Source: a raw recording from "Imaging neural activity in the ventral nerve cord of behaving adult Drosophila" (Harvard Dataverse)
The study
The authors open the dorsal thorax of adult flies to image the nerve cord by two-photon microscopy while the tethered animal moves its legs on an air-supported ball. They record pan-neuronal activity and sparse ascending or descending neurons.

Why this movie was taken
It is one whole trial of many, collected to learn when Moonwalker Ascending Neurons, which run from nerve cord to brain, are active during behaviour. Adult female, MAN > GCaMP6s, tdTomato. Left: x-z cross-section of the neck connective; a dorsal and a ventral axon pair are labelled, but spots are not individually identified and may include other axons. Cyan: GCaMP6s (calcium); red: tdTomato (activity-independent); white: both. Shared shifts or changes suggest tissue motion, which is uncorrected. 0.104 µm/px horizontally; depth scale and fly left/right unknown. Right: infrared side view; yellow is a computed tint for pixels that moved; black where video is missing (video covers 0.7-217.3 s). 300 frames, 0.727 s apart, each averaging 2 scans, smoothed, fixed contrast. One camera snapshot per frame, so steps and walking direction are not resolved. No air puff registered.

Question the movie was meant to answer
Does GCaMP signal change relative to tdTomato in any axons, in which, and how does any change relate in time to the fly's movements?

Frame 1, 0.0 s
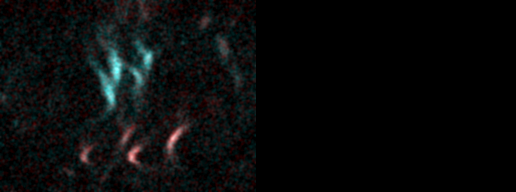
Moonwalker Ascending Neurons carry signals from the leg-controlling circuits of the ventral nerve cord to the brain, their axons climbing through the neck connective, which is cut here in cross-section. In other work, the moonwalker neuron set was identified through backward walking, with the ascending cells thought to help by suppressing forward walking; what these axons report during spontaneous behaviour is the question here. When an axon fires, voltage-gated channels admit calcium and GCaMP6s brightens within a fraction of a second, then fades over a second or more. tdTomato, in the same cells, does not sense calcium, so a GCaMP rise without a matching tdTomato rise suggests activity, whereas a shared change suggests tissue motion.

At the start, several elongated, branching profiles in the upper, presumably dorsal, group are already GCaMP-dominated, while four curved profiles below carry both proteins with tdTomato prevailing. That is more profiles than two axon pairs would give, so other axons or split profiles are probably included. The upper group may be active or have high resting calcium, but differing expression of the two proteins could give the same contrast; only change over time will tell. Behaviour is unknown now because the camera has not yet started.

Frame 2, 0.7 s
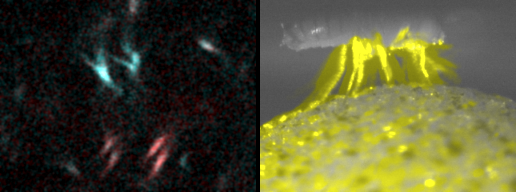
The fly is very active as behaviour comes into view: most of its legs and much of the ball surface are marked as moving while the tethered body stays still. Legs and ball moving together suggest walking, though its direction is unknown.

The neck connective is probably being tugged at the same time, by thoracic and neck muscles or by pressure changes as the legs work. The dorsal, GCaMP-dominated axons look shorter and displaced, the four ventral tdTomato-dominated profiles have gone from curves to slanted streaks, and profiles carrying both proteins have appeared or brightened at the sides. Because both labels deform, and movement during a scan also warps the outlines, this is better explained by tissue motion than by a change in firing.

The dorsal axons keep their high GCaMP relative to tdTomato during this movement. That would fit sustained firing during walking, but also a fixed expression difference; a still period is needed to separate the two.

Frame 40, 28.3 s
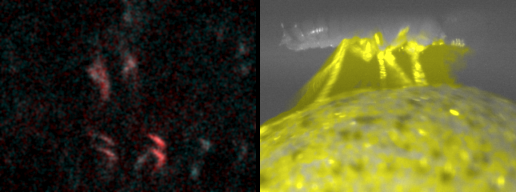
The dorsal axons' calcium rises and falls several times as the fly alternates walking with short stands, then drains away during sustained walking. The fly stands with its apparent front legs waving around 2 to 3, 11.6 to 13 and 18 s, and otherwise moves legs and ball vigorously. Dorsal GCaMP, strongly dominant at first, reaches parity with tdTomato by 3.6 s and is below it by 5.8 s, dominates again at 8.0 to 8.7 s, fades to parity through the second stand, and recovers from 14.5 s to a peak at 22.5 s. It then falls steadily, and tdTomato prevails by 28.3 s although legs and ball never pause. Expression cannot reverse a ratio this fast, so a fixed expression difference no longer explains the early contrast. The axons probably fired in bouts, with calcium cleared as firing dropped. Movement alone does not predict the signal; gait or direction might. Tissue motion could still have brought different axons into the plane.

One ventral axon goes from clearly tdTomato-dominated at 21 s to parity at 22.5 s, near the dorsal peak, then sinks back. Its partner is somewhat paler near 6 s and otherwise tdTomato-dominated. The ventral axons appear as two single streaks, then as bent or doubled ones, so the earlier four profiles were probably two axons distorted or doubled by neck movement.

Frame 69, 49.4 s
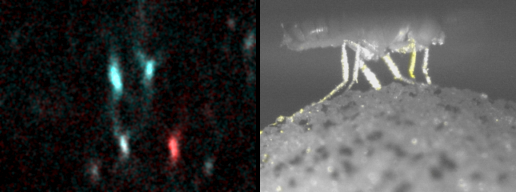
The dorsal pair of axons has most likely begun firing strongly as sustained walking breaks up, shortly before the fly stops. From 28 to 46 s the legs and ball move without pause, and both dorsal axons sink to dim, tdTomato-dominated profiles, as expected of axons with low calcium. The ball slows at 47.2 to 48.0 s, GCaMP starts to recover at 48.0 s, and by 48.7 s it is bright in both, several-fold up while tdTomato has barely changed. The legs are still working then; only at 49.4 s are the ball and most legs still. A shift of tissue would not simply brighten one protein, though different axons entering the plane cannot be fully excluded. The rise leads the full halt by one or two samples, with about one sample of timing uncertainty.

The halt itself is therefore unlikely to be the trigger. Slowing or a change in how the legs work the ball fits better, and one leg reaches far along the ball at 49.4 s. In other recordings these neurons signalled pushing of the ball and backward walking more prominently and forward walking more weakly (PMC10076225), so a switch from walking to pushing is a reasonable guess that this view cannot confirm.

One ventral axon gains GCaMP to near parity between 45.8 and 48 s and keeps it; its partner stays tdTomato-dominated, so the ventral pair does not share the size of the dorsal response.

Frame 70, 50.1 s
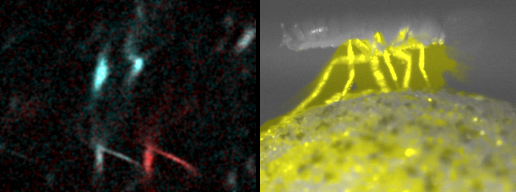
The fly has started moving again, and the dorsal axons still hold high calcium. All visible legs have changed position and the ball is moving, so the stillness was brief. Both dorsal axons remain strongly GCaMP-dominated with little change in brightness. That fits either continued firing or slow GCaMP6s decay, since 0.7 s is too short to separate them. The calcium rise that began as walking broke up therefore outlasts both the stop and the restart, and neither brings a distinct change of its own.

The neck connective is probably pulled again as the legs work. The dorsal and ventral axons shift the same way, and each ventral axon becomes a bent pair of arms in both labels, as if it moved during or between the two averaged scans. Yet one ventral axon stays near parity and the other tdTomato-dominated. This distortion preserved their label ratios, which strengthens the case that the earlier dorsal rise reflected calcium.

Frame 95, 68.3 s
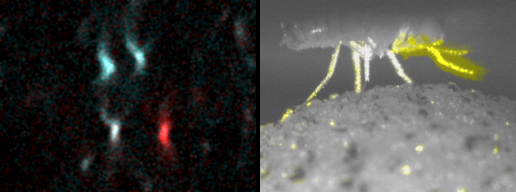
The dorsal axons have held high calcium for about 18 s, much longer than GCaMP6s normally takes to decay, so they have probably kept firing, or fired again before the signal faded. Both remain GCaMP-dominated throughout, with relatively little tdTomato, even when neck motion bends or doubles their profiles.

The fly's movement is broken up while this signal stays high. The ball turns around 53 to 55 s, slows sharply around 52 and 56 s while the legs keep working, and speeds and slows repeatedly up to 67 s. By 68.3 s the standing legs are still and the apparent front legs are extended off the ball and moving, perhaps rubbing. From 28 to 46 s, when calcium was low, legs and ball moved without any such interruption. Neither movement nor stopping alone therefore sets this activity, but interrupted leg work suits it better than steady walking. A guess is that the fly is pushing against the ball or switching between actions, which this view cannot resolve.

The ventral axons change less: one stays near parity and is slightly GCaMP-led around 57 s, while its partner remains tdTomato-dominated.

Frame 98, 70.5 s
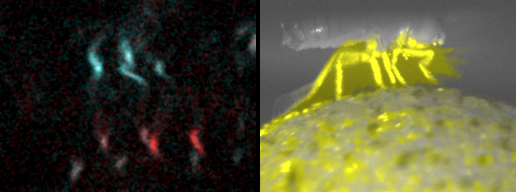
The dorsal axons probably eased their firing briefly, then raised it again as the fly resumed vigorous leg movement. While the standing legs stayed planted and the end legs still waved, GCaMP weakened toward parity with tdTomato. It remained low by 69.8 s, when the legs were back on the ball and the ball was moving, then became strongly dominant at 70.5 s with all visible legs in motion. The rebound therefore follows the first visible movement by about one sample, though tissue motion could have contributed to so brief a dip.

The neck connective is pulled sideways abruptly: each layer now shows three main profiles, as expected if two axons were caught in two positions about one axon spacing apart. The extra profiles are probably duplicates, not newly active neurons.

The near-parity ventral axon becomes more tdTomato-dominated from 69 s onward and does not share the dorsal rebound; its partner stays tdTomato-dominated. A small independent calcium fall is possible.

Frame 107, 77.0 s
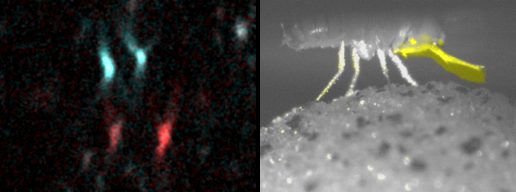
The dorsal axons keep their calcium high through two bouts of movement and two pauses, so their firing probably does not follow each start and stop. The legs and ball move until about 72 s, the ball is nearly still at 72.7 s while some legs move, both move again from 73.4 to 76.3 s, and by 77.0 s the fly stands with its apparent front legs extended off the ball and moving, perhaps rubbing together.

GCaMP dominates throughout. Its dimmer look during the second bout is probably the axons' signal spread over smeared, duplicated profiles as the connective is pulled, because compact, bright profiles return with stillness. The same standing, leg-extended posture preceded the dip near 69 s, but no clear dip is visible yet, so posture alone does not explain it.

One ventral axon, closer to parity at 72.7 s, is clearly tdTomato-dominated by 77.0 s. Both views are little distorted, so a small calcium fall is plausible, independent of the dorsal pair. Its partner stays tdTomato-dominated.

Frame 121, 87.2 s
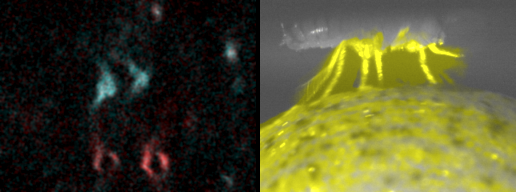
The dorsal axons probably cut back their firing while the fly was moving, then raised it again, ending their long stretch of mostly high calcium. When the standing fly set legs and ball in motion by 78.5 s, GCaMP still dominated. It then fell to near parity with tdTomato by 80.7 s, and tdTomato prevailed by 82.1 s. A fall over a few seconds suits GCaMP6s decay. GCaMP led again from 83.6 s and dominates at 87.2 s, though less brightly than at 77.0 s.

The ball slowed around 82 s while the legs kept moving, so the recovery began near that lull but continued through renewed vigorous movement. Movement again occurs with both low and high calcium.

The ventral axons change places: the one that has so far been strongly tdTomato-dominated pales toward parity at 79.9 to 80.7 s as the dorsal pair fades, while the usually paler one becomes redder than it. The first returns toward tdTomato over the next several seconds. Opposite changes argue against one shared optical effect and suggest that this axon, too, can gain calcium. Pulling of the connective duplicates and bends both pairs, so a different stretch of axon in the plane could contribute.

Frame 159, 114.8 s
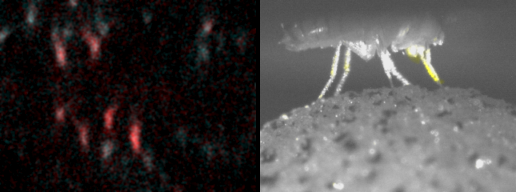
The dorsal axons probably went through several lulls and recoveries, then shut down as the fly settled into standing. Their GCaMP slips to parity at 89.4 s in vigorous movement and dominates again by 90.8 s. It weakens from 96 s and is near parity at 98.1 s; the nearly still, undistorted view at 97.4 s already shows the weak lead, so this dip is probably real. GCaMP then dominates from 98.8 to about 105 s through short pauses and restarts and weakens during walking to 111 s. When the fly stops and waves its apparent front legs at 112.7 s it is at parity, and within 1.5 s of standing tdTomato prevails.

Stands at 99.6 and 103.2 s are brief and catch high calcium, whereas in this longer one it drains, so standing seems to end the activity rather than drive it. tdTomato in the axons is no brighter at 114.8 s than at 105.4 s, so their redder look is loss of GCaMP. The connective is displaced and doubled at 114.8 s despite nearly still legs, just after a rounded part beneath the head, possibly the proboscis, has moved, so leg movement is not its only source of pull.

One ventral axon is at parity around 98 to 105 s, mostly alongside high dorsal calcium, and again near 112 s as dorsal calcium falls; its partner stays tdTomato-dominated.

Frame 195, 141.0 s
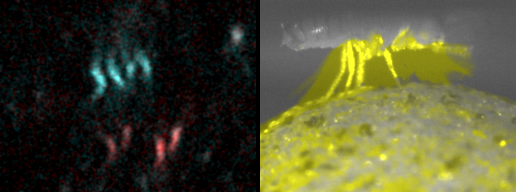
The dorsal axons probably fired in two rounds, each beginning as the fly set off, with a silence while it stood between them. The fly restarts at 116.3 s, and their GCaMP regains a modest lead by 117.0 s and dominates from 123.5 to 125.7 s. The fly then stands from 125.7 to 131.6 s, at first with its apparent front legs extended and moving. Through this stand GCaMP falls steadily, to parity by about 127.5 s and well below tdTomato by 130.1 s, the ratio halving about every 2 s, in mostly compact profiles. Such a smooth fall suits calcium clearance after firing stops. Legs and ball move again from 132.3 s, GCaMP is back at parity by 133.0 s, leads by 133.7 s and dominates from 135.9 to 141.0 s.

Both rises therefore follow the start of movement within one or two samples. Late in the stand a rounded part beneath the head, possibly the proboscis, extends, and the axons are doubled although the legs are planted. The four dorsal profiles at 141.0 s are probably two axons duplicated, since the ventral pair doubles too.

The paler ventral axon also loses GCaMP during the stand, regains parity around 135 s, and is tdTomato-dominated again by 141.0 s; its partner is redder during the stand and tdTomato-dominated throughout.

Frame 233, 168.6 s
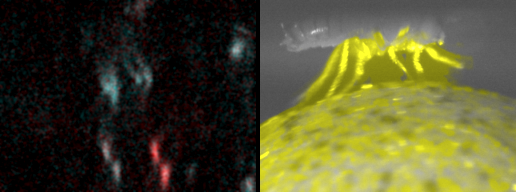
The dorsal axons probably fell silent while the fly stood, then fired again as soon as it moved, for about 13 s. The fly stops at 145.4 s with their GCaMP still very bright, then stands until 150.4 s, latterly with its apparent front legs extended and waving. GCaMP fades throughout, reaching parity at 148.3 s, and tdTomato prevails by 150.4 s in compact profiles. The bright signal at the start of the stand is therefore best read as calcium left from preceding movement. The ball begins to turn at 151.2 s, GCaMP is at parity by 151.9 s and strong by 153.4 s, and it dominates to 165.7 s through interrupted movement with brief halts. By 168.6 s, after some 2 s of vigorous movement, it is only slightly ahead; firing has probably eased, though smeared profiles make the size of the fall uncertain.

One ventral axon is GCaMP-led at 145.4 s, fades during the stand, stays low at 154.8 s when the dorsal pair is already high, and is GCaMP-led again from 163.5 to 165.7 s. Its partner also reddens during the stand and is palest around 159 to 161 s, including a compact view at 159.2 s. The different timing strengthens the case for real ventral activity, not tied to dorsal firing or shared between the two ventral axons.

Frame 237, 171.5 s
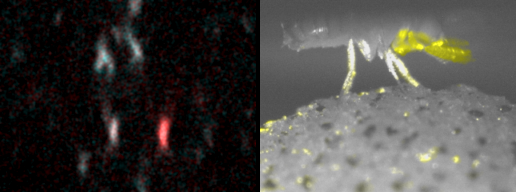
The dorsal axons probably keep firing only weakly as the fly goes from vigorous movement to standing. Their GCaMP holds a modest lead over tdTomato while the legs and ball move, slips to about parity at 170.1 s, then recovers slightly as the ball slows. By 171.5 s the ball and planted legs are nearly still and only the extended, apparently front, legs move, perhaps rubbing, yet GCaMP remains just ahead. This stand thus begins with calcium already low and brings no bright rise, unlike the stop at 49.4 s, which the axons entered already active. The connective is less smeared now, so the still-weak lead supports a real drop in calcium since 164.2 s; the brief dip came amid distortion and is uncertain.

The connective is pulled sideways at 169.3 and 170.8 s. The strongly tdTomato-dominated ventral axon then appears twice, about one axon spacing apart, which supports duplication of axons rather than newly active ones. Its partner stays near parity or slightly tdTomato-led, so neither ventral axon clearly responds to the stop.

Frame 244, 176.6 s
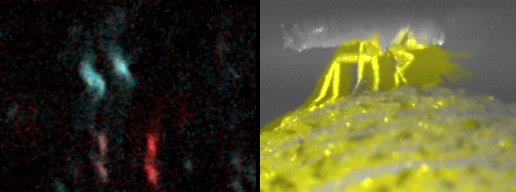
The dorsal axons probably fell silent as the fly settled into standing, then fired strongly just after it set off again. Their GCaMP slips to parity with tdTomato at 172.2 s and below it from 173.0 to 175.1 s, as the waving legs return toward the ball and the fly becomes almost motionless by 174.4 s. A fade over a few seconds suits calcium clearance, and the early part comes with little distortion.

The standing legs stir at 175.1 s and the ball is moving vigorously by 175.9 s, when GCaMP is only near parity in dim, duplicated profiles; it strongly dominates both axons at 176.6 s. The rise follows movement onset by one or two samples, as after the stands that ended at 116, 132 and 151 s. Fading in a stand and recovery on setting off is thus becoming a regular pattern.

The ventral axons show no matching GCaMP rise, arguing against a shared optical effect. The near-parity one becomes tdTomato-led, and its partner stays so. The connective is badly distorted at 174.4 s despite near-stillness; a rounded part beneath the head, possibly the proboscis, had extended at 173.7 s and may pull it.

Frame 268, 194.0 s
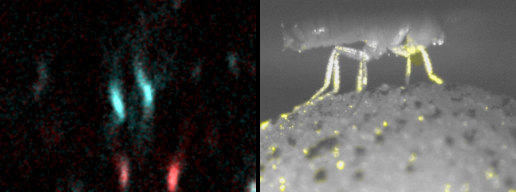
The dorsal axons probably keep firing for several seconds after the restart, fall quiet through a stand and a bout of vigorous walking, then fire strongly again before the fly next slows to a near-stop. Their GCaMP dominates through interrupted leg movement from 179.5 to 183.2 s, and fades while the fly stands from 183.9 to 186.1 s, still leading at 185.3 s. It gains only a modest lead when movement resumes at 186.8 s and slips slightly below tdTomato at 189.7 to 190.4 s, after about 2 s of vigorous movement. It leads again at 191.1 s as the ball slows and dominates from 191.9 s onward while the legs are still working. At 194.0 s both axons are very bright, with the ball almost still.

The bright view at 194.0 s therefore shows activity that began 2 to 3 s earlier, not a response to stopping. As at 49.4 s, steady walking broke up first and the near-stop came later. The slow rise after the restart at 186.8 s shows that setting off does not always recruit these axons strongly.

One ventral axon becomes GCaMP-led at 182.4 s in both its duplicated profiles, returns toward parity by 185.3 s, then is tdTomato-led. Its partner stays tdTomato-dominated, supporting brief activity in one axon alone.

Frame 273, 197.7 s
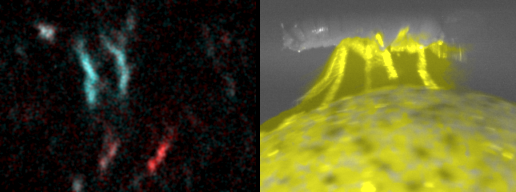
The dorsal axons probably keep firing as the fly goes from a near-stop through stepping, a brief halt and vigorous movement. Their GCaMP stays strongly dominant as the legs stir at 194.8 s, the ball starts to turn, almost everything stills at 196.2 s, and legs and ball move hard by 197.7 s. Calcium already present at 194.0 s should have faded noticeably over 3.7 s without further firing. The signal is somewhat dimmer and paler by the end, so firing may be easing, but bending of the profiles could account for some of that. Neither the halt nor the restart brings a distinct new rise, which again fits activity outlasting individual movements.

The connective is pulled about one axon spacing sideways at 194.8 s and duplicates both pairs, with dorsal copies alike in label ratio, so no new axon need be active.

One ventral axon drifts to near parity around 197.0 s, then is slightly tdTomato-led; this is too small and distorted to call activity. Its partner stays tdTomato-dominated.

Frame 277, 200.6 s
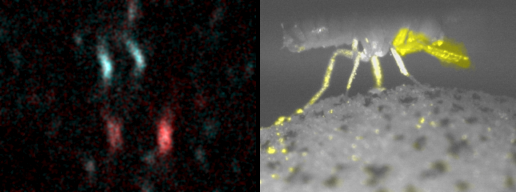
The dorsal axons probably eased their firing during vigorous movement and recovered only modestly, if at all, as the fly came to stand. Their strong GCaMP lead shrinks by 198.4 s and is modest by 199.1 s, while legs and ball still move hard. By 200.6 s, with the ball still and mainly the extended front legs moving, both axons look brighter, but tdTomato brightens nearly as much as GCaMP, so most of the change is the profiles becoming compact again. The ratio stays well below that at 194 to 196 s.

At 199.9 s, as the ball slows, the dorsal pair is caught in two overlapping positions. The GCaMP-richer copies lie where the axons settle at 200.6 s, and the paler copies lie nearer their previous position. If these are successive scans, calcium may have risen slightly around the halt, though different stretches of axon in the plane could do the same.

The ventral axons bend and cross over themselves. The paler one becomes more tdTomato-led by 200.6 s and its partner stays tdTomato-dominated, so neither shows a lasting gain.

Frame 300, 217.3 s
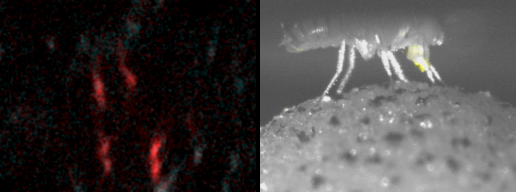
The dorsal axons probably fade in one stand, fire again as the fly sets off, then fall silent in the next, longer stand. Their GCaMP slips to parity by 202.1 s, when the fly has stood with its front legs waving and is just beginning to stir, and dominates again at 203.5 to 205.0 s as legs and ball move. The fly stops at 205.7 s. GCaMP then fades, still leading at 206.4 s with the front legs waving, near parity by about 208 s, below tdTomato by 209.3 s with all six legs planted, and lowest at the end of the trial. The ratio halves about every 3 to 4 s, which suits calcium clearance as firing tails off, and the compact profiles late in the stand support it. tdTomato itself is little brighter overall than at 203.5 s, so the redder look is mainly loss of GCaMP. This resembles the fades during earlier stands.

A part beneath the head, apparently not a leg and probably the proboscis, extends and retracts repeatedly from about 207 s to the end. The connective often doubles both pairs over the same period despite planted legs, so mouthpart, neck or gut movement may pull it. The ventral axons end tdTomato-dominated; one paler copy at 214.4 s is not matched by its duplicate, so it is weak evidence of firing.

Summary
Moonwalker Ascending Neurons carry information from the nerve cord toward the brain. Firing admits calcium, which brightens GCaMP6s but not tdTomato. The two dorsal axons repeatedly switched together between high and low calcium, usually over seconds. GCaMP was high at the start, varied to 24 s, then drained during sustained walking and stayed low until about 47 s. It rose at 48 to 49 s as that walking broke up, just before a halt, and stayed high until about 78 s, too long for the decay of one burst. It was later low around 82, 114, 130, 150, 175 and 190 s, recovering each time, and faded from 206 s to the end as the fly stood. The fly alternated steady walking, interrupted leg and ball movement, and stands with front-leg waving or apparent proboscis movement. The ventral axons mostly stayed tdTomato-dominated, with smaller, separately timed gains. Neck motion often bent or duplicated both pairs.

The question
The movie answers much of it. GCaMP clearly changes relative to tdTomato in both dorsal axons: compare 47.2 with 48.7 s, 175.1 with 176.6 s, and 205.7 with 217.3 s. One ventral axon gains GCaMP at times, best at 57, 145, 164 and 182 s; its usually redder partner has smaller gains near 80 and 160 s. The dorsal signal relates to movement in three ways. In all seven stands of about 2 s or more it fell, the ratio halving roughly every 2 to 4 s. In seven of nine restarts after stands of two samples or more it rose within three samples (for example 116, 132, 151, 175 s). Among moving periods it was higher when movement was interrupted than when the ball turned steadily, as at 28 to 46 s. A second trial of this fly shows the same three tendencies. High calcium early in a stand (49.4, 145.4 s) was already present beforehand. In other recordings these neurons signal ball pushing and backward walking more prominently and forward walking more weakly (PMC10076225), which fits, but neither pushing nor direction can be confirmed here. Uncorrected motion and sparse camera sampling leave exact lags uncertain, and axon identities are unconfirmed.

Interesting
1. The dorsal axons go quiet both in steady walking and in standing, and become active on restarting or when walking breaks up. They may report pushing, or a change of action, rather than movement itself. I am fairly sure of the pattern, unsure of the meaning. Ball velocity and tracked legs, aligned to motion-corrected traces, would test it; making the ball harder to turn should raise the signal if pushing drives it.

2. The ventral axons change separately from the dorsal pair and from each other: one is GCaMP-led at 164 and 182 s, while the usually redder one pales near 80 and 160 s. They could be different neuron types or carry side-specific signals. Confidence is low to moderate, because distortion is common. Single-cell labelling with ratio traces and tracking of each leg would test it.

3. The connective shifts even when the legs stand still, typically in stretches when a probable proboscis is moving (around 115, 130, 174, 185 and 207 to 217 s), and much less during front-leg waving. Feeding-related, neck or gut movements may pull on it. The association is fairly clear; the cause is a guess. Close-up video synchronised with tdTomato displacement, with the proboscis fixed or free, would test it.

